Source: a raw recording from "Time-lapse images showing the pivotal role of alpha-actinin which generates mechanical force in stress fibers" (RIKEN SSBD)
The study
The authors use mouse C2C12 myoblasts expressing an shRNA against all four isoforms of the actin crosslinker alpha-actinin, or a non-targeting shRNA. The collection holds confocal movies of stress fibers, FRAP of GFP-actin, and 4-hour phase-contrast movies of sparse cells on fibronectin-coated glass or soft gel.

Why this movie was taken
It is one of several control recordings in a single-cell migration assay, collected for comparison with knockdown cells and between substrates. Live cells expressing non-targeting shRNA were seeded sparsely on a 2.3 kPa fibronectin-coated polyacrylamide gel and grown overnight. Single panel; grey is phase contrast (37 °C, 5% CO2), with no fluorescent marker. 25 frames, 10 min apart, 0 to 240 min; 0.441 µm per pixel, field 353 x 265 µm. No stimulus or drug is recorded. Seven focal planes 2 µm apart were taken; one fixed plane, the sharpest overall, is shown. Contrast is fixed, so bright halos can clip; drift and background are uncorrected. Stationary blurred rings are probably out-of-focus material or optics, and whole-field brightness changes are probably instrumental (both inferred).

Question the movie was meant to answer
How, if at all, do control cells change shape and position on a soft substrate over 4 hours?

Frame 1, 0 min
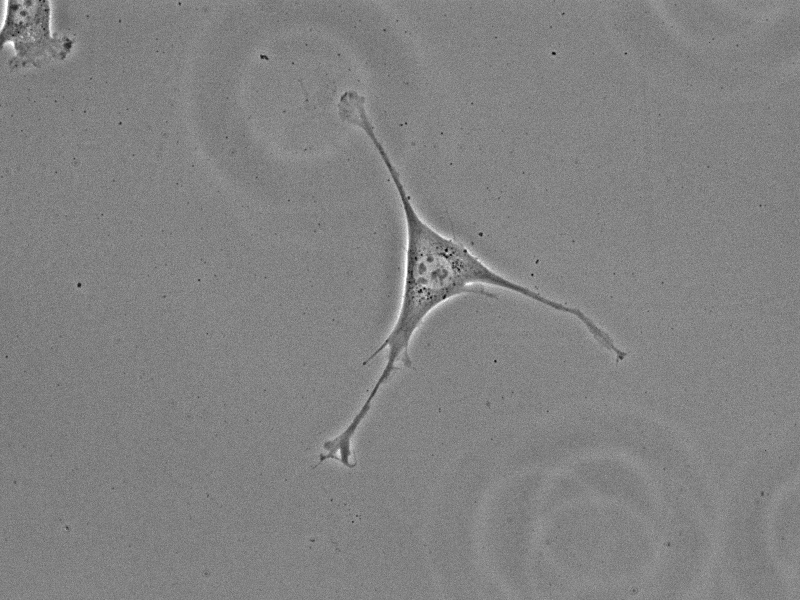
This control myoblast has put out three long processes and has not committed to one direction, so it probably sits in a tug-of-war between competing adhesive ends. Two arms run roughly 55 µm from a compact body and the third about 75 µm. The upper arm ends in a rounded, spread pad and the lower one in a forked foot, both possible sites of actin-driven protrusion, while the third tapers to a small tip that could be either advancing or holding on. The smooth, inward-curving edges between arms suggest a cortex under tension, pulled taut between adhesions. Short spikes near the base of the lower arm may be small protrusions or retraction remnants.

The single nucleus, with prominent nucleoli, lies centrally among dark granules, probably vesicles or lipid droplets, and gives no clear sign of polarity. A second cell with a ruffled edge just enters the field at a corner, too far away for contact.

In adherent cells generally, integrins grip fibronectin while actomyosin bundles, crosslinked by alpha-actinin, pull on it; migration requires one end to advance and another to release. Here alpha-actinin should be intact and the gel is soft, so the movie tests which arms persist, and whether the body follows. Adhesions and forces themselves are unlabelled.

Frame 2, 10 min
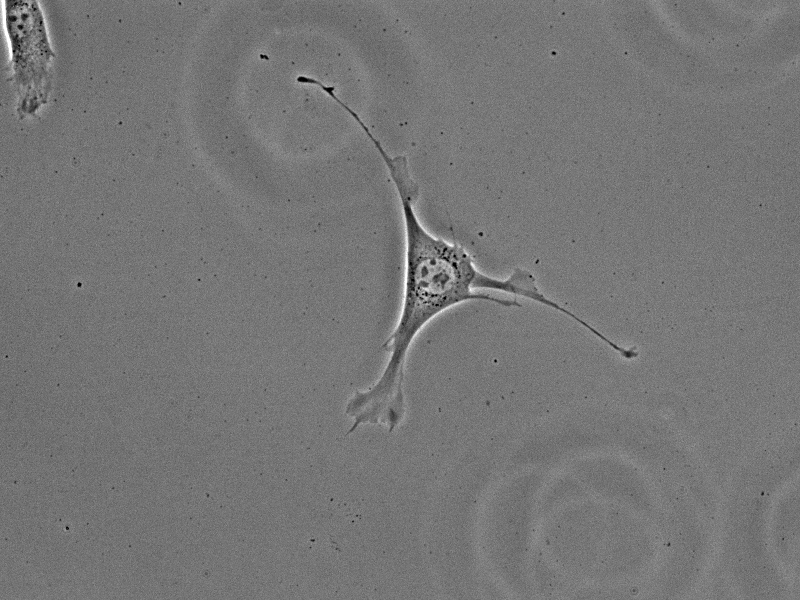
The myoblast is rebuilding all three arms without moving its body: the nucleus shifts less than 2 µm, so no arm has yet won the tug-of-war. The lower arm changes most. Its forked foot withdraws by roughly 15 µm, and the arm now ends in a broad, thin fan with two pointed corners. Probably the distal adhesions released while branched actin pushed out a lamellipodium nearer the body, though ten minutes between frames hides the order.

The upper arm reaches about 20 µm farther, but its pad has collapsed into a narrow, dense tip, so it gains length while losing spread area. That tip now lies against a faint, specked trail that was already on the gel at 0 min, perhaps residue left by an earlier process, so the arm may be extending over ground used before. The third arm keeps its tip within a few micrometres and thins, which favours holding on. Both have put out small flat sheets along their shafts, so protrusion is not confined to the tips. A slender branch beside the third arm lengthens by about 10 µm, suggesting active protrusion there.

The corner cell also extends farther into the field.

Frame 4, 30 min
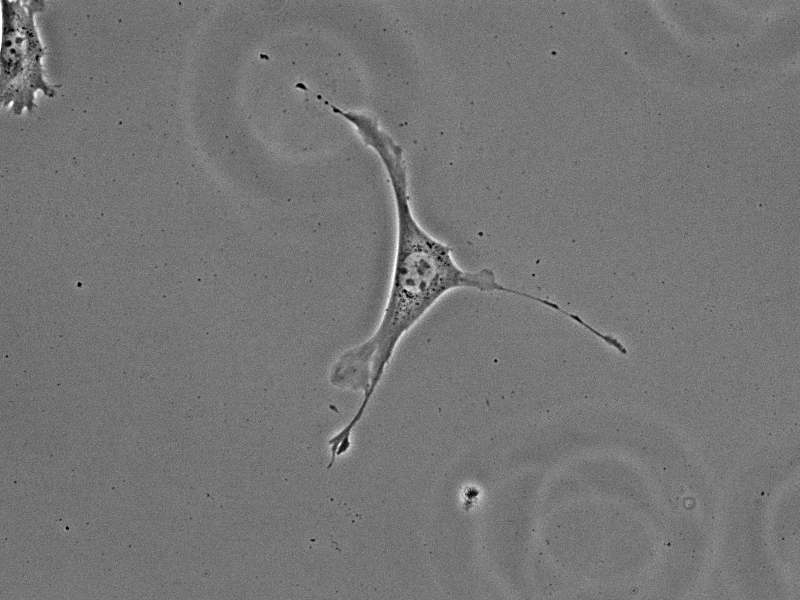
The myoblast is starting to align along its upper and lower arms. Its nucleus drifts about 7 µm away from the third arm and turns by roughly 75°, its nucleoli moving round together, so the interior is being reoriented as the body shifts. The third arm's broad base has drawn in to a thin, beaded shaft while its tip withdraws only about 5 µm, which supports a passive anchor and means the body moves before that tip lets go. The slender branch beside it is no longer separate, so the earlier protrusion did not last.

In the upper arm, a broad sheet advances roughly 25-30 µm along the existing process. The thread beyond it thins into beads, probably a membrane tether losing its cytoskeletal support, while its tip ends close to where it began.

The lower fan splits into two prongs, then narrows to a single stalk with a dense, forked foot. One prong leaves a fragment on the gel, suggesting that its adhesion held while the membrane broke. Meanwhile, a small side protrusion expands into a rounded lamellipodium about 20 µm across. New sheets thus form nearer the body as distal ends thin or tear.

The corner cell's edge becomes spiky without clear advance, but its nucleus moves roughly 9 µm farther into the field, so that cell's body is travelling.

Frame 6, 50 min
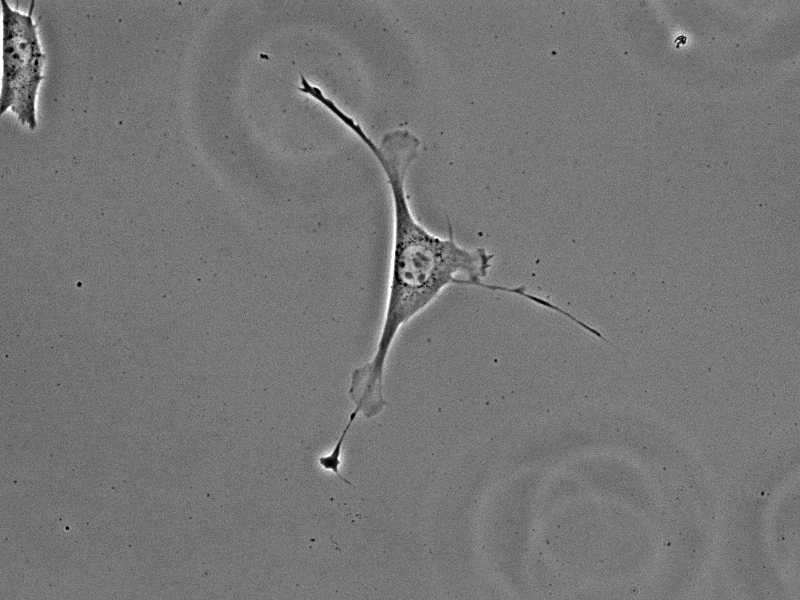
The myoblast is replacing its protrusions about as fast as it builds them, and now shows a weak bias away from its thinning third arm. That arm's tip barely moves at first, then slips inward roughly 9 µm between 40 and 50 min, probably as an adhesion gives way. Its shaft stays attached. The sheet at its base is lost, and a small ruffle beside it on the body grows into a lamella about 20 µm across with a dense, folded edge.

The upper arm refills to almost its former tip, so my reading of a failing tether was premature: the beading was reversible. A new fan then branches from its shaft. On the lower arm, the rounded lamellipodium is gone by 40 min while the foot spreads; that foot then collapses to a dense knob near its old site, and another sheet opens behind it.

The nucleus shifts only about 4 µm toward the upper arm. Probably Rac-driven actin bursts form wherever tension permits, without stable adhesion to turn them into travel.

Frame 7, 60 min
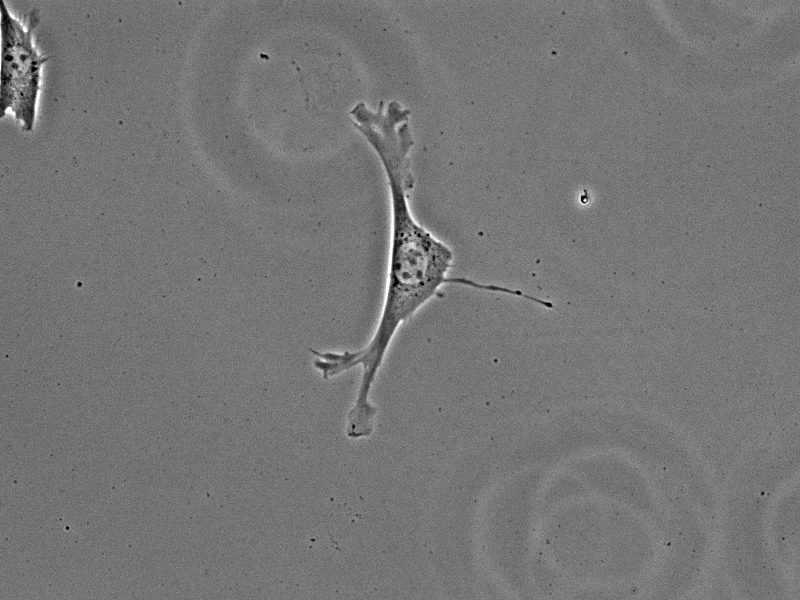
The myoblast is letting go of its distal ends and putting new protrusion nearer the body, mostly along the upper-lower axis. The third arm loses its hold: its tip slides in by about 27 µm, three times the previous step, and the shaft now carries dense swellings, probably gathered membrane and cytoplasm. The nucleus moves only about 2 µm, so this release did not free the body at once; either that arm bore little of the load or its shaft still holds.

The lamella beside it has also collapsed by roughly 16 µm; its folded edge at 50 min was probably ruffling from poor adhesion.

In the upper arm, the long thin end withdraws some 25 µm. It uncovers the faint, specked trail that lay there before the arm arrived, with one new bead on it that the arm may have shed. The fan that branched from its shaft advances about 13 µm and widens into a lobed front, so one sheet has now outlived a frame. The lower arm's dense knob withdraws, leaving a small pad, while a forked branch extends about 20 µm from the shaft. The cell is being reshaped far faster than it moves, although its small steps have by now carried the nucleus about 10 µm from its starting point.

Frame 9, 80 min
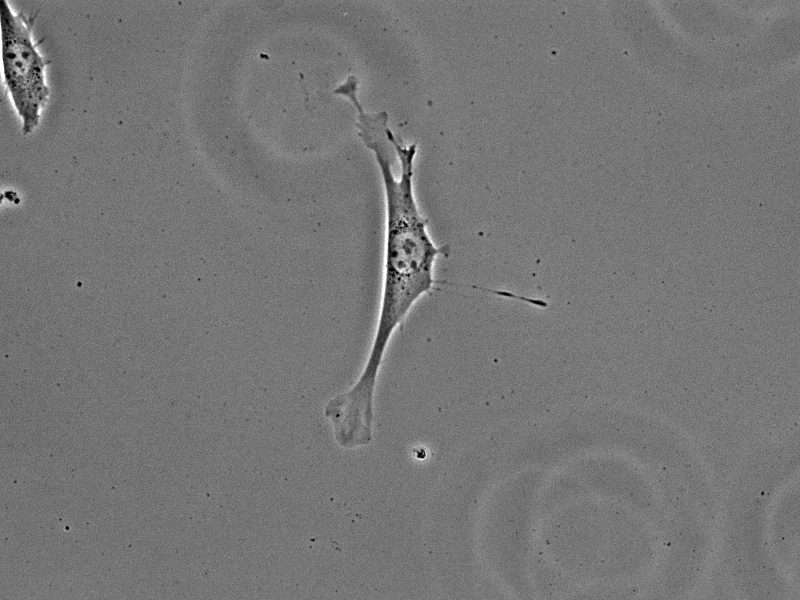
The myoblast has pulled itself into a spindle along its upper and lower arms, but it still spends its sheets rather than travelling on them. The upper fan does not last: by 70 min it has narrowed to a thread with a small pad at its end, while a new perforated sheet about 20-25 µm across opens on the flank nearer the body. By 80 min that sheet has collapsed into a dense stub, and another has filled out along the thread, whose pad lies roughly 12 µm beyond the old front. The surviving adhesion thus probably serves as a track for fresh actin-driven protrusion.

The lower arm loses its forked branch, then a sheet along its shaft gives way to one broad terminal fan.

The third arm has re-anchored, so its earlier slide was not complete release: its tip moves only about 2 µm while its base stretches into a barely visible thread. The nucleus shifts about 5 µm toward the upper arm, away from that anchor, a small gain in the same direction as before.

The corner cell tapers into a pointed end.

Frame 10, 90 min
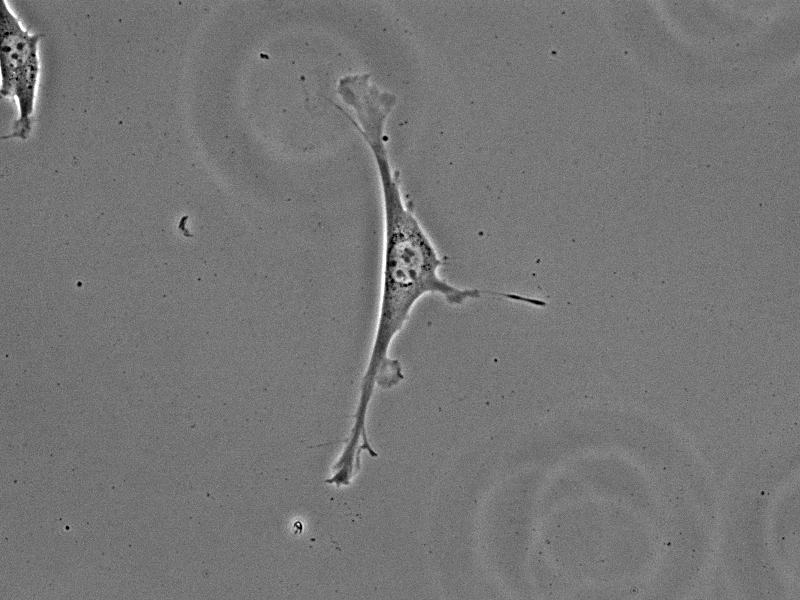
The myoblast reinvests in all three arms, and the nucleus gives back its last gain, moving about 5 µm away from the upper arm, so the earlier bias was not yet travel. At the upper end, the terminal pad and the sheet behind it have become one fan about 25 µm wide, with hardly any gain beyond the old pad. This supports the idea that the surviving adhesion acts as a track for protrusion. The neighbouring stub has been withdrawn, perhaps freeing membrane and actin for the fan.

The lower fan has given way to a narrow, dense foot some 17 µm farther out, with a short side fork and a small new sheet on the shaft. The arm therefore lengthens as it loses spread area.

The third arm's tip holds still while a process about 20 µm long grows from the body along its thread. That barely visible link was thus still a usable route, and the spindle shape was temporary.

The corner cell's pointed end has narrowed to a stalk with a small foot.

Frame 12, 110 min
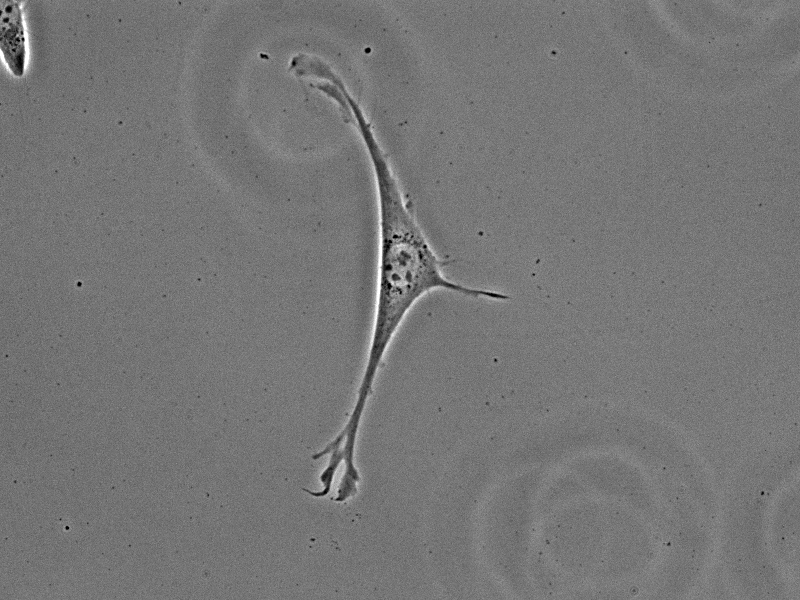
The myoblast is committing to its long axis: the two main arms lengthen while the third slides home. The third arm's regrown process is gone by 100 min, so its reinvestment there was brief. Its tip then slips inward, about 5 µm followed by 10 µm. Hold, slide and hold again suggests stick-slip adhesion, with myosin tension probably reeling in a weakening trailing end. The nucleus still shifts only about 2 µm.

The upper fan collapses into dense, pointed branches. One reaches forward and is withdrawn within ten minutes, while the branch facing away from the third arm refills into a curved lobe about 15 µm farther out. Surviving branches thus probably seed the next lamellipodium and can steer the arm. A sheet on its flank is lost.

The lower foot becomes spiky, then three-toed, gaining about 8 µm overall. Sheets on its shaft come and go.

The corner cell has reversed. It withdraws its stalk and foot, leaving a blunt end nearly 30 µm back, and its nucleus moves out of the field with that end, about 8 µm by 100 min and farther after. Its former front has thus become a retracting tail, while our cell's body stays nearly still.

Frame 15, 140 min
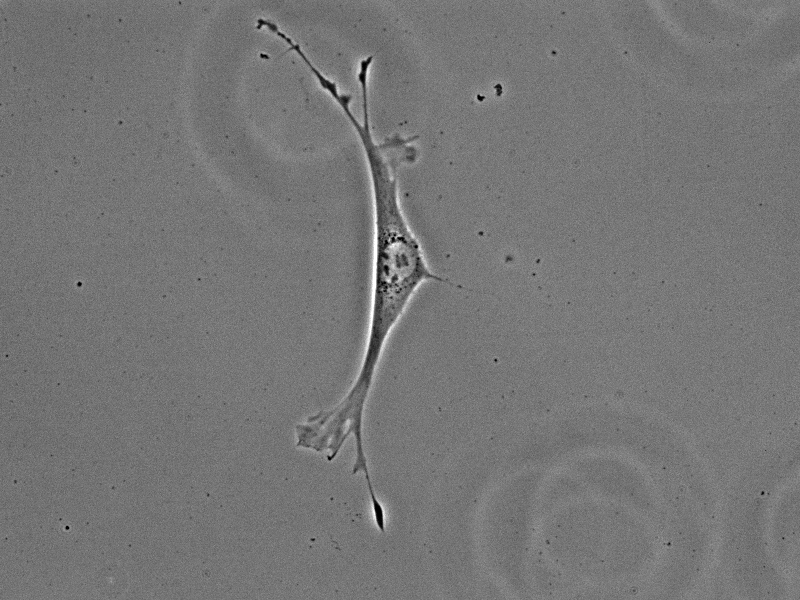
The myoblast stretches further instead of travelling: it spans about 230 µm tip to tip, up from roughly 195 µm, while its nucleus ends within about 2 µm of its start. The two main ends thus probably balance each other.

Both ends gained reach, then switched from protruding to holding. The lower tip reached its present site by 120 min and stayed as the shaft thinned and its end thickened into a dense teardrop. The upper end became a hooked, beaded thread. New sheets opened behind both ends. Flaps facing the third arm appeared by 120 min; the lower one became a forked spur, then vanished. A rounded lamellipodium on the lower shaft at 130 min gave way to a perforated fan pointing away from the third arm, and an upper sheet was replaced by a spike about 30 µm long.

The third arm, still slipping inward, dwindled to a beaded strand, probably a tether bearing little load. The corner cell's end withdrew from the field.

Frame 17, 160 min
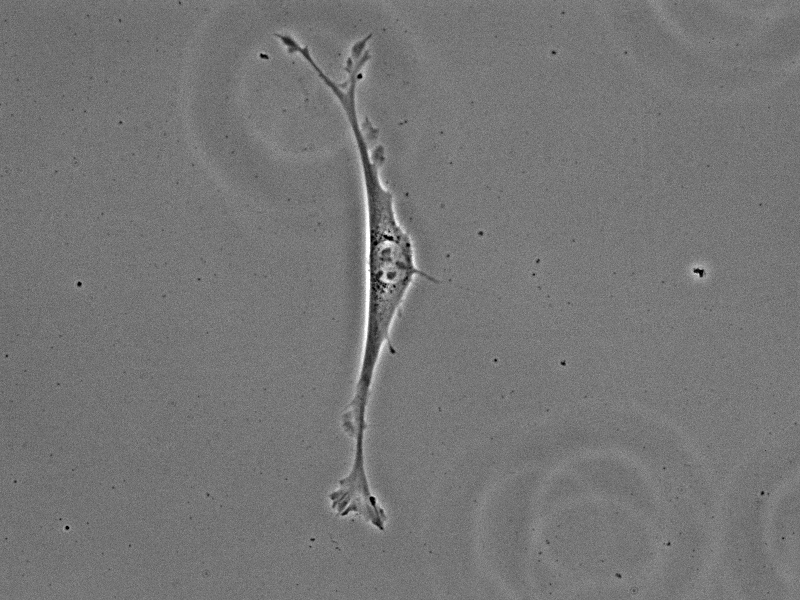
The myoblast is straightening between its two main ends as its tie to the third arm weakens. Its nucleus moves about 4 µm away from that arm over the two intervals together, and the bowed body flattens. The third arm, now a short spike on a faint thread, may therefore have carried more sideways load than I judged earlier. Between 150 and 160 min the nucleus also turns by about 50° without losing its place, so forces around it are unbalanced enough to spin it; what pulls on it is not shown.

The lower end gives the clearest support for adhesions acting as tracks. Its dense tip stays fixed while, by 150 min, the perforated fan collapses to a stalk still pinned at the fan's old edge and a new sheet opens on the opposite side. By 160 min the stalk is gone and a broad lamellipodium, about 24 µm wide, has filled out to the held tip.

The upper hooked thread withdraws about 10 µm by 150 min, then nearly holds. Beside it the neighbouring spike gives way to a sheet, which resolves into a forked branch reaching about 10 µm past the spike's old tip. Each step is small, but together they have put the nucleus about 20 µm from where it began, mostly sideways from the third arm.

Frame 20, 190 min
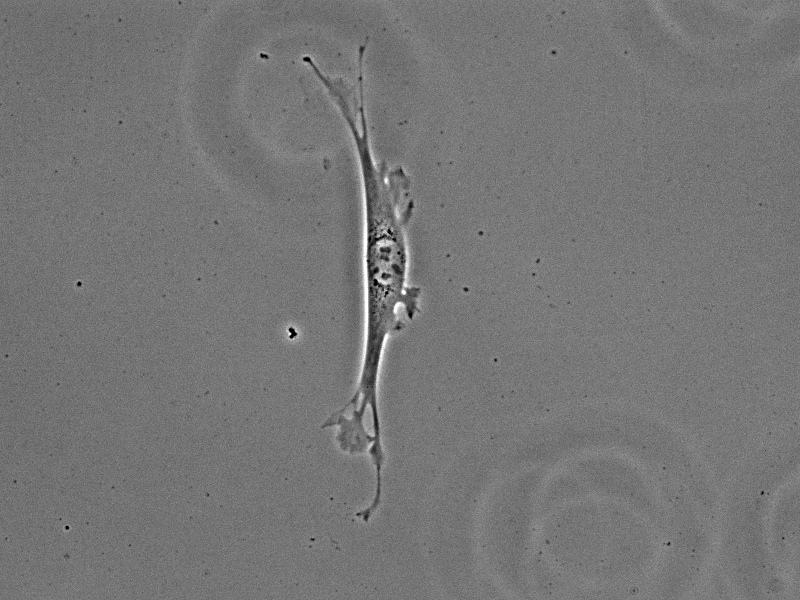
The myoblast loses its tie to the third arm and its body hardly responds, so by now the two main arms hold it in place. By 170 min the spike has gone from its old site, leaving a dense bead with its thread on the gel where the spike's tip had been. At 180 min the bead lies about 9 µm farther out. A snapped elastic strand should recoil within seconds, so the bead was probably still held at 170 min by a strand too thin to see, or was drawn outward slowly afterwards. The nucleus moves only 1-2 µm and the bulge beside it flattens, so little sideways load remained.

The lower end weakens my idea of a lasting anchor: it withdraws about 23 µm by 170 min as a broad lamellipodium fills the arm. A narrow process then extends almost to the old site and holds. Behind it, a ruffled sheet faces the third arm's side at 180 min, but is gone by 190 min, when a perforated fan occupies the opposite flank.

One upper branch lengthens about 10 µm, then retracts some 27 µm after 180 min as a thin sheet opens along it. Its neighbour shortens, then recovers. New ruffles on the body suggest protrusive actin activity remains unpolarised.

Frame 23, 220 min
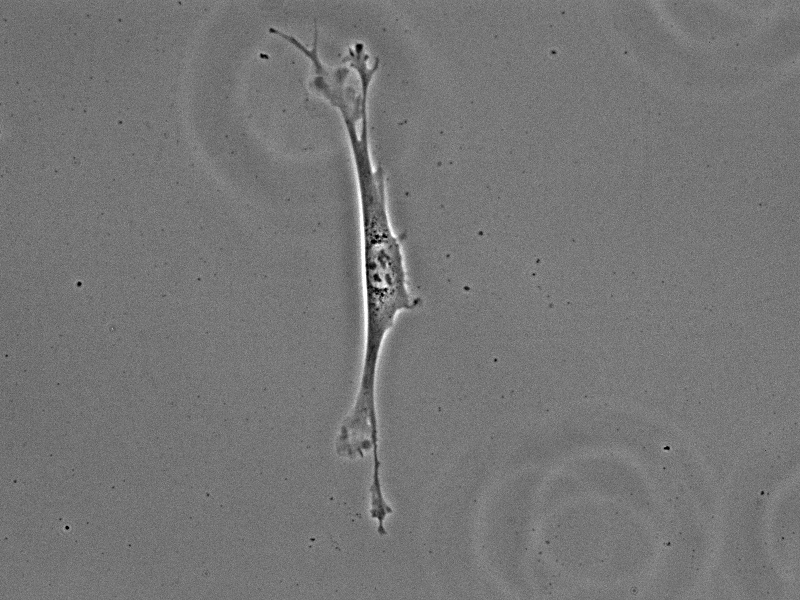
The myoblast pulls in and regrows its lower end without letting the body travel. By 200 min the perforated fan collapses, leaving strands and a side thread about 31 µm long. By 210 min the thread shrinks to a stub and the main tip withdraws roughly 26 µm. A narrow process regains that distance by 220 min while a new sheet opens behind it. This is the second return to nearly the same site, perhaps along leftover tethers or residue.

At the upper end, a sheet joins the two branches, then splits. The branch farther from the third arm's side advances about 20 µm into a fork, while its neighbour shortens and recovers.

The third-arm flank bulges again at 200-210 min as ruffles give way to a dense point, then flattens, so a bulge there need not report load from the old tether. The nucleus looks rounder during the bulge and narrower afterwards, probably squeezed by cortical tension, but shifts only about 2-3 µm.

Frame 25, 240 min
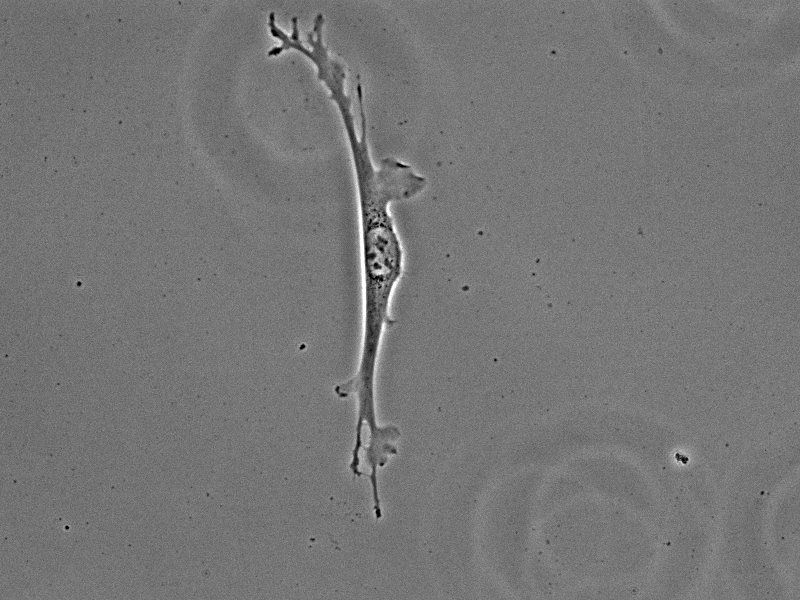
The myoblast ends with a small, coherent shift toward its upper end, without clear commitment to travel. Its nucleus moves about 6 µm that way, mostly by 230 min, while the farthest upper tip gains roughly 7 µm and the lower tip ends about 8 µm short of its 220 min site. Tip-to-tip length thus stays near 225 µm; an earlier gain of this size reversed.

At the upper end, the fork becomes four dense toes as its neighbouring branch thins and withdraws about 15 µm, so one branch probably now carries most adhesion. The lower end splits into three prongs at 230 min. By 240 min the side prong is gone, and a hooked stub stands about 30 µm from its old tip, nearer the body, either the withdrawn prong or a fresh protrusion. A new sheet opens on the opposite flank.

The third-arm flank trades its dense point for a thin process beside the nucleus, then for a 20 µm sheet nearer the upper arm. Over four hours, three arms have become two, but lateral protrusion continues, probably because actin assembly remains unpolarised on this soft gel.

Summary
This C2C12 myoblast probably balances actin-driven protrusion, adhesion to fibronectin and actomyosin tension, none of them labelled here. It began with three arms in apparent tug-of-war. Thin sheets opened repeatedly near the tips and along the shafts, but most collapsed within 10-20 min. From 50 min the third arm's tip slipped in steps, pausing between slides as in stick-slip adhesion, and by 170 min what was left of it had parted from the body, leaving a bead and thread on the gel. The upper and lower arms became the main axis: tip-to-tip length rose from about 165 µm at 0 min to 222 µm at 160 min and 225 µm at 240 min, as ends withdrew and regrew.

The body moved by small steps that added up: against stationary specks, the nucleus moved about 25 µm, mostly sideways from the third arm and about 20 µm of it by 160 min. Weakening of one anchor probably let the other two arms straighten and pull the body across, but the link is loose. About 7 µm of the sideways shift came at 10-30 min, as the third arm's base thinned and before its tip slipped, whereas the largest slip, 27 µm at 50-60 min, moved the nucleus only about 2 µm. The nucleus also turned, by about 75° at 10-30 min and 50° at 150-160 min, partly turning back later.

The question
This control cell changes shape continually and ends as a two-armed spindle, while its nucleus moves about 25 µm net in 4 h, or 6 µm/h, along a path of about 55 µm. The displacement is mainly perpendicular to the final long axis, so it looks more like relaxation as an anchor weakens than directed migration. The movie answers clearly for this cell: 0, 50, 90 and 160 min show progressive loss of the third arm and sideways movement, and 240 min shows the elongated outcome. It answers only partly for control cells, because one cell stayed fully in view. The corner cell moved about 17 µm into the field between 10 and 60 min and then reversed out, and three cells in two other control recordings ended roughly 20-90 µm from their starts, so controls vary widely. It cannot show whether softness or alpha-actinin matters without the matched recordings.

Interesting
1. The body moved toward its smooth, inward-curving flank, which stayed almost sheet-free between the arm bases, while most body ruffles formed opposite. A tensed cortical actin cable may suppress protrusion there; at the concave edges of epithelial colonies, actin cables form where convex edges form focal adhesions (PMC10482382). The pattern is clear; the mechanism is a guess. Image LifeAct and myosin, then cut that edge with a laser.

2. Beaded, thread-like processes refilled or regrew (upper arm, 50 min; lower arm, 220 min), and the upper arm's tip at 10 min reached a faint trail already on the gel. Surviving adhesions or residue could guide new actin; in fibroblasts on soft gels, lamellipodia ruffle for lack of stable adhesion but are steadied where a filopodial adhesion is present (PMC4167701). I am moderately confident of reuse, less so of the cause. Image paxillin, actin and membrane every few seconds.

3. The nucleus narrowed from roughly 18 to 12 µm across and lengthened from about 15 to 21 µm along the final cell axis, at nearly constant projected area. Its early turn accounts for part of the width change, but the later elongation is real and fits lateral cortical compression; height was not measured. Confidence is high for the turning and elongation and low for the cause. Combine 3D nuclear imaging with myosin or dynein inhibition, or LINC-complex disruption.

